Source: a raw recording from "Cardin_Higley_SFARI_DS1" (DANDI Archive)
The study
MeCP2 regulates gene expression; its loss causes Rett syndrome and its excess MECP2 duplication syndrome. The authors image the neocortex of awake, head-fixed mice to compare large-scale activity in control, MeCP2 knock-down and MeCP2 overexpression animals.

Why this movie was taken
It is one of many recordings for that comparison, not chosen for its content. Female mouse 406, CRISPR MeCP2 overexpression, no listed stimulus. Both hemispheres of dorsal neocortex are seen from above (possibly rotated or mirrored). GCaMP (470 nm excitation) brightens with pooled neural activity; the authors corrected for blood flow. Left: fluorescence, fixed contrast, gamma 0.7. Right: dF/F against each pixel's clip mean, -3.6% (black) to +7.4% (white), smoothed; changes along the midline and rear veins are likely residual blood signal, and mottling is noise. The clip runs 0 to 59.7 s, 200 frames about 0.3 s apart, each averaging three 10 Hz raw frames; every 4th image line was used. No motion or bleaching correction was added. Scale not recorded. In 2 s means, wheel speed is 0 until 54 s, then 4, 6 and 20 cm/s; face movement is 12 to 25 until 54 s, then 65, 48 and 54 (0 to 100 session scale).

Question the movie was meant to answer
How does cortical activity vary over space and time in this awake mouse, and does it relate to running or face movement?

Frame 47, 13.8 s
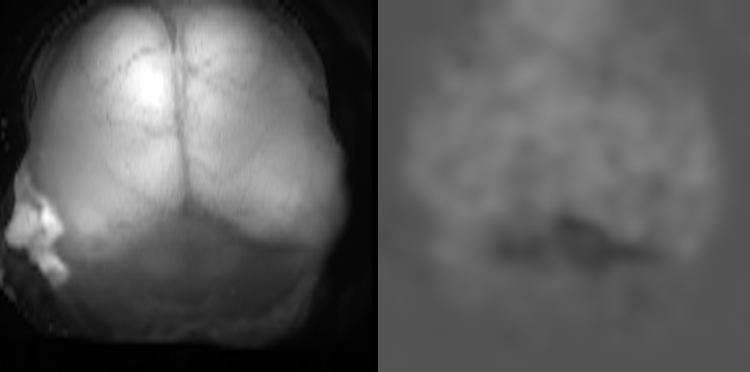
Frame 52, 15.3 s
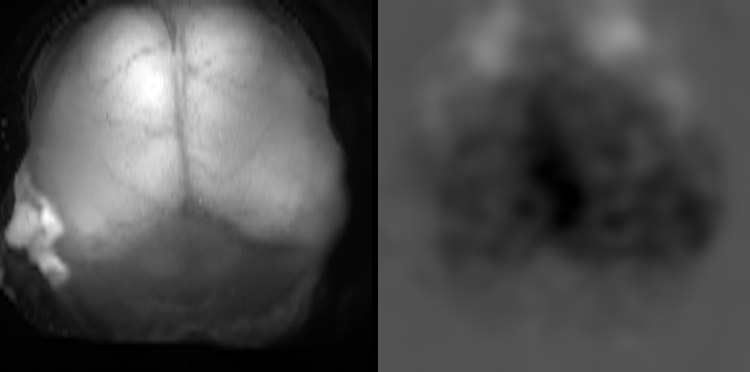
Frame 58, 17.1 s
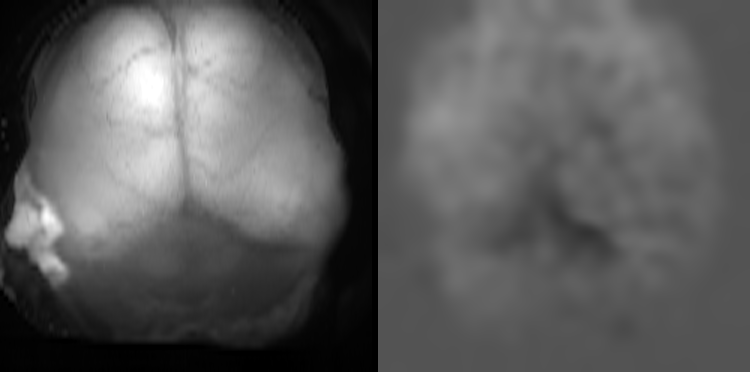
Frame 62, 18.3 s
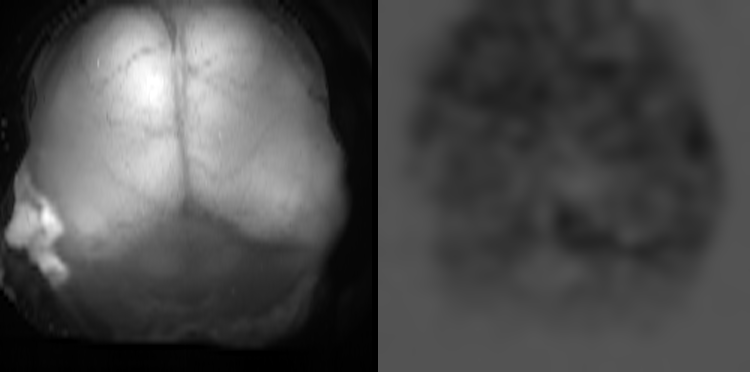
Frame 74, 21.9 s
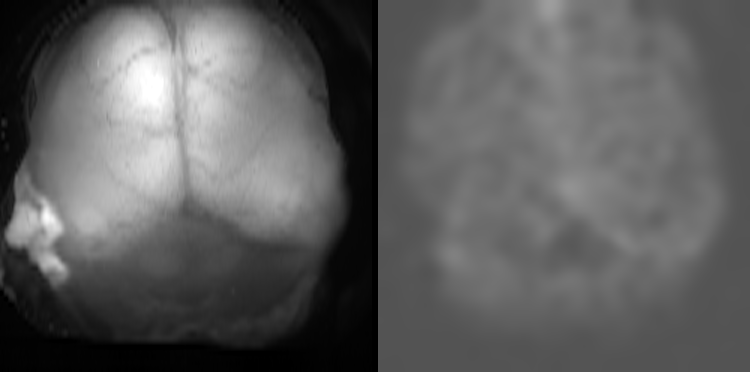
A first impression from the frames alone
Frontal networks brighten while the rest of dorsal cortex falls silent. Frames show two matching frontal patches above their mean at 14.7 to 15.3 s while medial posterior, visual and somatosensory areas fall toward the bottom of the scale. The notes record an active rise in the patches, so slow GCaMP decay alone does not explain them. Weaker versions recur near 17.7, 22.2, 36.0 and 50.1 s. Inference: thalamic or recurrent frontal loops keep running, or are released, when shared cortical drive is withdrawn. The order is not fixed, since frontal cortex fell first near 39.3, 46.5 and 48.3 s, so the system may switch between two kinds of shutdown.

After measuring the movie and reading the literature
One frontal burst outlasts a cortex-wide wave
In one resting mouse, during 1 of 23 waves of brain activity, two matching frontal patches kept brightening while the rest of the cortex dimmed; the cause is unknown, and this strong form was not seen in five other recordings.

The tests that would settle the cause cannot be run here: frame-by-frame face or pupil video, the reflectance channel, and any thalamic or spiking measurement. What follows is one event, 1 of 23 waves in one clip, with no equal in five other movies.

At rest this mouse's cortex brightens and dims broadly, without one fixed rhythm. At 13.8 s every region is up. By 14.7 s two matching frontal patches have climbed from about 1.2% to 3.3% above their resting mean while retrosplenial, visual and central cortex decline; at 15.3 s frontal is +2.3% and the posterior mean -1.5%. The patches move together (r 0.91) and the image does not shift. Indicator decay cannot make a signal rise, so the brightening is active. Averaging three frames or measuring against the clip mean could not create it.

The posterior 'silence' is ordinary: troughs about as deep occur at 2.4, 9.6 and 13.2 s. The frontal burst is what stands out, beyond phase-shuffled data (p = 0.003). Of four claimed recurrences one holds, one is weak and two are not dissociations; frontal-high/posterior-low frames are no commoner than in surrogates (p = 0.25), and later in the clip nothing exceeds them (p = 0.54).

Frontal cortex does tend to come late in this clip: it peaks later in 13 of 23 waves and earlier in 3. I first took the event as an extreme case of this lag. A lagged prediction speaks against that: it gives at most about 1.2% at the peak, where 3.3% is seen, a miss of 3.6-3.9 SD. The event still uses the ordinary frontal pattern (r 0.88 with the event excluded). So a separate frontal burst rode on a late-arriving wave. That it is neural is likely; why it happened is unknown. A facial twitch too brief for the 2 s averages is the main rival, though the later movement onset began posteriorly before turning frontal. Residual blood signal may deepen the midline fall.

The proposed withdrawal of shared drive is untested, and two kinds of shutdown are not supported: 21 falls fit one Gaussian better than two. The lag is absent in four other movies and slightly reversed in this mouse's other session, so nothing links it to MeCP2.

No source paper was found. The nearest work opened, PMC5401891, describes posteroanterior waves becoming commoner towards waking beside the opposite direction. What remains as new is the size and duration of one frontal burst.

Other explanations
1. Brief orofacial or whisker movement driving frontal motor cortex, about 20%. For: bilateral frontal-anterolateral pattern; a burst not predicted by posterior activity suggests a separate input. Against: 2 s face averages are flat and wheel speed 0; the real movement onset starts posterior/central (map r -0.60, -0.58 at frames 179-180). But it turns frontal at frame 182 (r 0.50). Decisive test, frame-level face video, cannot be run.

2. Residual blood signal, about 8%. For: darkest fall near the midline sinus; reflectance regression cannot be run. Against: patches lie off the large vessels, contrast survives without retrosplenial cortex, rise takes about 1.2 s.

3. Heartbeat aliased at 10 Hz, about 2% for the event; could add to background rhythm or lags. A focal 4% rise from trough is not expected of it. Not testable here.

4. First reader's frontal loops running on or released when shared drive is withdrawn, about 7%. The burst beyond linear prediction is compatible, but the posterior trough is ordinary in depth and thalamic silencing cannot be run.

5. Two kinds of shutdown: not supported. One Gaussian beats two over 21 falls (BIC 54.3 v 60.4; without the largest 41.8 v 50.3). Small n has little power.

6. Peri-ripple retrosplenial deactivation, under 5%: PMC9876570 describes a dip within about 0.2 s in voltage with glutamate rising, not a frontal burst in passages read.

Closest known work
Nearest: PMC5401891 (opened in passages). Voltage imaging of global slow waves in mouse dorsal cortex from anaesthesia towards waking. Same: repeated motifs including a posteroanterior 'visual to motor' motif, commoner towards awakening in 5 of 6 animals, alongside anteroposterior motifs. In that motif secondary motor cortex is described as a starting region with visual cortex and primary motor cortex as the end, so it is not the same order if the patches are M2. Differs: voltage, barbiturate recovery, window lacking far frontal cortex. Left as new: one frontal burst about 1.2 s long, larger than the usual lag predicts.

PMC10015011 (opened in passages): awake mouse voltage waves; large waves persist but are fewer, with sleepy phases. This event not isolated in the passages read.

PMC9876570 (opened in passages): awake ripple-linked retrosplenial deactivation; no frontal burst there.

PMC5328594 (opened in passages): spontaneous GCaMP motifs in awake mice; thalamic neurons tied to varied maps with longer depression. Relevant to the thalamic idea, not a test of it.

PMC6829116 (opened in passages): human fMRI, several global propagation paths.

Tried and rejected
- Motion, duplicated frames, saturation (0.07% of rest pixels) and clip-mean bias as causes: rejected.
- Averaging and excerpting: three-frame averaging blurs timing to about 0.3 s but cannot create a rise over 3-4 frames; 5 px smoothing spreads patches but cannot give two hemispheres the same time course; the clip-mean reference can only shift each pixel by a constant. Line subsampling likewise. The 60 s excerpt does limit the count: one event cannot give a rate. The authors' blood correction was upstream and cannot be checked.
- Extreme ordinary lag as full explanation: rejected by lagged prediction.
- Two clusters of falls: not supported.
- Lag as a general feature: 0 of 4 other movies (asymmetry -0.14, -0.03, 0.03, 0.05).
- Genotype effect: no support; one animal, and not in its other session or two other OE mice.
- Surrogates are Gaussian-like, so any isolated burst, neural or not, can exceed them; p = 0.003 does not identify a cause, and becomes about 0.015 after allowing for five oriented movies.

